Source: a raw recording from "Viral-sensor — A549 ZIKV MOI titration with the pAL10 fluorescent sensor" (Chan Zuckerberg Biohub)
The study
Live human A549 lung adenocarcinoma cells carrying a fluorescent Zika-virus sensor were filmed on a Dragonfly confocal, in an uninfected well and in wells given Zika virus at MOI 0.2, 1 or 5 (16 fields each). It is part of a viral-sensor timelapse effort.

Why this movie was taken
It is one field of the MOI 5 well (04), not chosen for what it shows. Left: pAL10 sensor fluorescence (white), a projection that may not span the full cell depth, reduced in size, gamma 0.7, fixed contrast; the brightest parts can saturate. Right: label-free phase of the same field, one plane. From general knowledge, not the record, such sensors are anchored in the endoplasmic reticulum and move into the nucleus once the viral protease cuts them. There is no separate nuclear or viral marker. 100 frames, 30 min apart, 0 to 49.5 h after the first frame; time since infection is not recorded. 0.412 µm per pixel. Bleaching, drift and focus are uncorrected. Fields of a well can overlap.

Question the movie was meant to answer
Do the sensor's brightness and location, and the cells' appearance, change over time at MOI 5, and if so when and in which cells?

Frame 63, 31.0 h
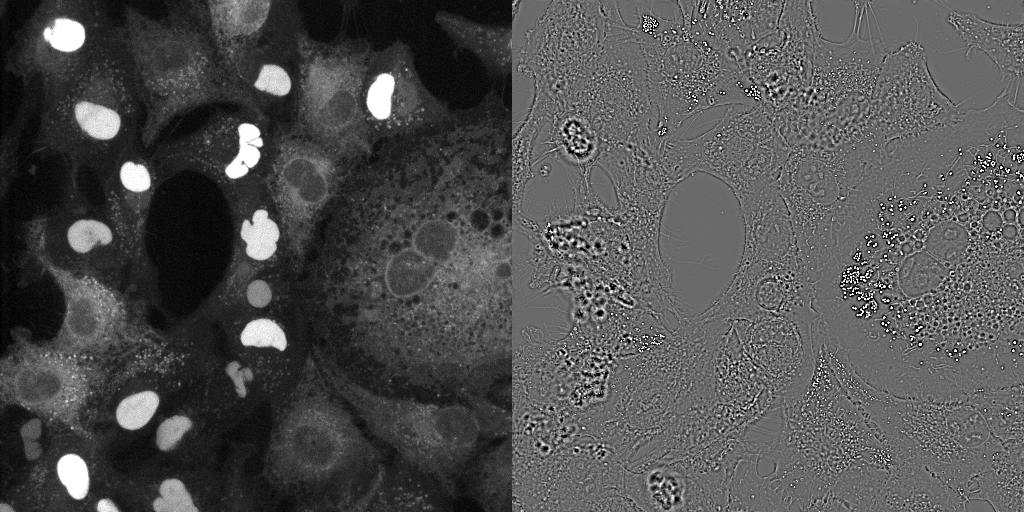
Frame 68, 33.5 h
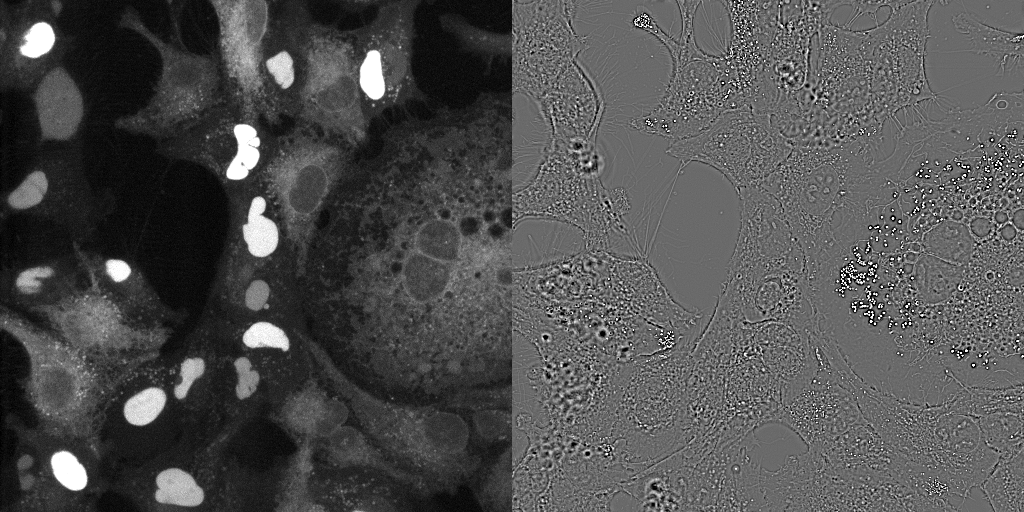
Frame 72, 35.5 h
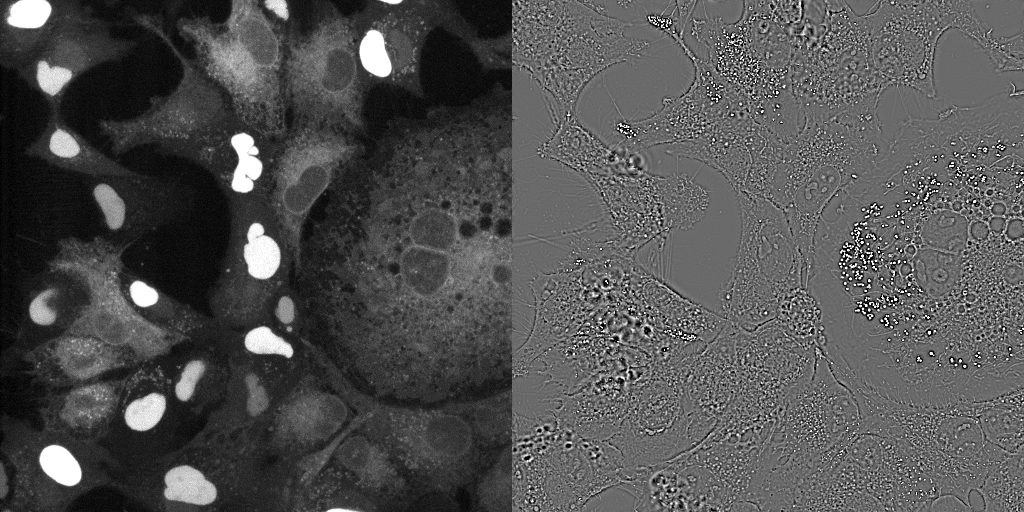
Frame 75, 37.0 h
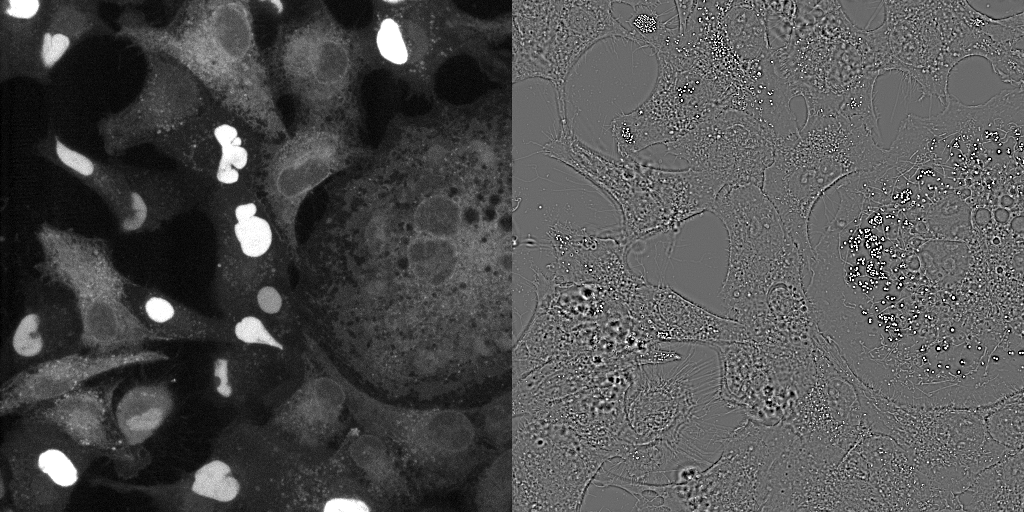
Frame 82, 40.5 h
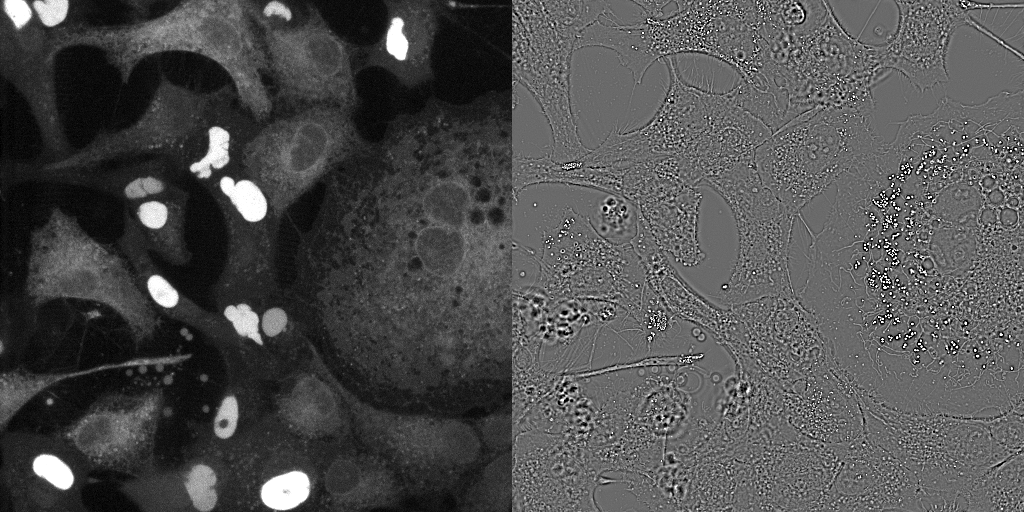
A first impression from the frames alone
The same interphase nucleus appears to rupture and reseal twice and its cell survives. Frames: cut fragment floods a still-spread cytoplasm at 34.5 h and is back in the nucleus by 35.0 h. The same happens at 38.0 h, with the nuclear outline still visible, and the nucleus is bright again by 38.5 h. The cell is alive at 49.5 h with one of the brightest nuclei left. Established: strained nuclei in other cells can rupture in interphase and reseal. Inference: pressure from the infected cytoplasm strains the envelope, exposing nuclear DNA to cytoplasmic sensing. Similar spills at 42.0-42.5 h in other cells end in collapse, so repair capacity may decide fate. An aborted mitotic entry or a transient block of nuclear import is an alternative.

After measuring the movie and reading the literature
A lobed infected-cell nucleus leaked twice and recovered
In one lung cancer cell with an active Zika sensor, a bright protein held in a misshapen nucleus spilled into the cell body at 34.5 h and again at 38.0 h, was largely back in the nucleus by the next picture half an hour later each time, and the cell was still alive at the end of the film.

First, what cannot be tested: no lamin, BAF, cGAS or mitotic marker, no second nuclear reporter, and uninfected nuclei hold no cut sensor to leak. Envelope rupture is therefore an inference and its cause is untested.

What is seen is one cell. Its lobed nucleus holds most of the sensor. At 34.5 h the nuclear level halves (0.87 to 0.43) and the cytoplasm rises from 0.09 to 0.23; half an hour later the nucleus is at 0.80. At 38.0 h it nearly equalises with the cytoplasm (ratio about 1.4) and is bright again at 38.5 h. Nuclear loss and cytoplasmic gain match roughly for spill 1 (622, 770) and closely for spill 2 (826, 787). A whole-footprint sum supports the first spill but not the second, where saturation and a neighbour interfere. Neighbours and frame median do not change. The projection can fake nuclear loss: one contracting cell elsewhere dims without cytoplasmic gain. It could not move signal from nucleus to cytoplasm in one flat cell twice. The cell lives to 49.5 h.

Mitotic entry is the serious rival. The mother of this cell also first leaked while spread and outlined, so one frame cannot decide. But the four floods followed into mitosis went on to rounding or contraction, whereas this one reverses by the next frame, twice, with the previous division only 12 h before the first. A lasting pore defect fits the quick recovery poorly.

The nucleus was lobed from division. Its bleb shrinks at the first spill and is absent at the second, then returns. It also persists through many quiet frames, so bleb-led rupture is plausible, not shown. One other cell has a bleb, a partial spill and recovery at 43.5 h. The sister and a neighbour spill at 42.0 h and collapse; four cells cannot show what decides fate.

No recovering spill was found in five other movies, but planted full spills passed all filters in only 38% of trials in the other MOI 5 fields, and not all candidates were viewed. Rarity is not established.

The record has no paper. PMC13761373 already shows repeated rupture of blebbed nuclei after mitosis in uninfected mouse fibroblasts; PMC7354628 reports Zika-altered nuclear envelope and pores. What remains new is one live example in a protease-positive cell, and a caution for reading such sensors: a brief fall in nuclear signal need not mean lost protease activity or death.

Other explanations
1) Aborted or transient mitotic entry (about 9%). For: this cell's own mother shows the same start. At frame 43 she is spread, outlined, with nucleus/cytoplasm 2.49 (6.07 before), and only later flooded and rounded; other3 frame 54 is similar. So a visible outline and flat cell in one frame do not exclude mitotic entry. Against: every flood I saw proceed into mitosis was followed by rounding or contraction and not by return of the same single nucleus at the next frame (main 43-47, other2 62-66, other3 50-54 and 54-64: 4 of 4); here it reverses within one frame twice, about 12 and 15.5 h after division.
2) Transient import block or pore damage (about 5%). For: Zika/dengue protease alters nucleoporins (PMC7354628). Against: fast loss and quick return twice.
3) Focus, projection or display artefact (<1%). A false loss of nuclear signal does occur in this data: other4 frame 42, where a contracting cell's total falls 1200 to 820 with no cytoplasmic rise. The target differs: its cytoplasm gains what the nucleus loses.
4) Dying cell (about 1%): fits the two cells that collapse, not this one.
Cause of fragility (viral damage, faulty division, or ordinary A549 fragility): not separable.

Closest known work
Nearest: PMC13761373 (opened, passages). NLS-GFP time lapse in mouse embryonic fibroblasts: blebs usually form within 12 h of mitosis, precede rupture, and lead to several ruptures in one nucleus. Same: blebbed nucleus, repeated rupture. Differs: mouse, uninfected; most ruptures within 25 min of bleb formation, whereas this nucleus was lobed about 12 h first. Left as new: one live example in a Zika-exposed, protease-positive human cell.
PMC7354628 (opened, passages): Zika/dengue protease alters nucleoporins, distended envelope by EM, cites extrusion sites and kidney-shaped nuclei; no live rupture in the passages read.
PMC9640912 (opened, passages): ER-anchored NLS reporter cut by dengue and Zika proteases; passages read report no nuclear leak.
Search abstract only: PMC8657813 (transient interphase rupture, ESCRT repair), PMC7529418 (ruptures and cell death with lamin deficiency), PMC12669966 (bleb ruptures by NLS-GFP), PMC5180086 (Zika and abnormal mitosis in neural progenitors).

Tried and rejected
Flood search and nucleus tracking in 6 movies; the tracker reported spill 1 but recorded spill 2 only as a gap. Spike-in test showed limited power. Rejected on viewing: other2 62, other3 50 and 55 (mitoses); other4 84 (dying); other4 45 (shrinking cell); other4 54, 60, 63 (no spill); other4 42 (contraction with signal lost); other2 88 (a flooded cell that breaks down, no recovery seen). 52 of 66 other4 candidates and 16 of 30 at MOI 0.2 were not viewed. Whole-footprint balance for spill 2 failed; fixed masks were used instead. Wrong-seed tracking in checks redone in a check. My first draft said that mitosis loses the nuclear outline at once; frame 43 contradicts this and it was withdrawn. No rate comparison (lobed/smooth, infected/mock): too few cells.

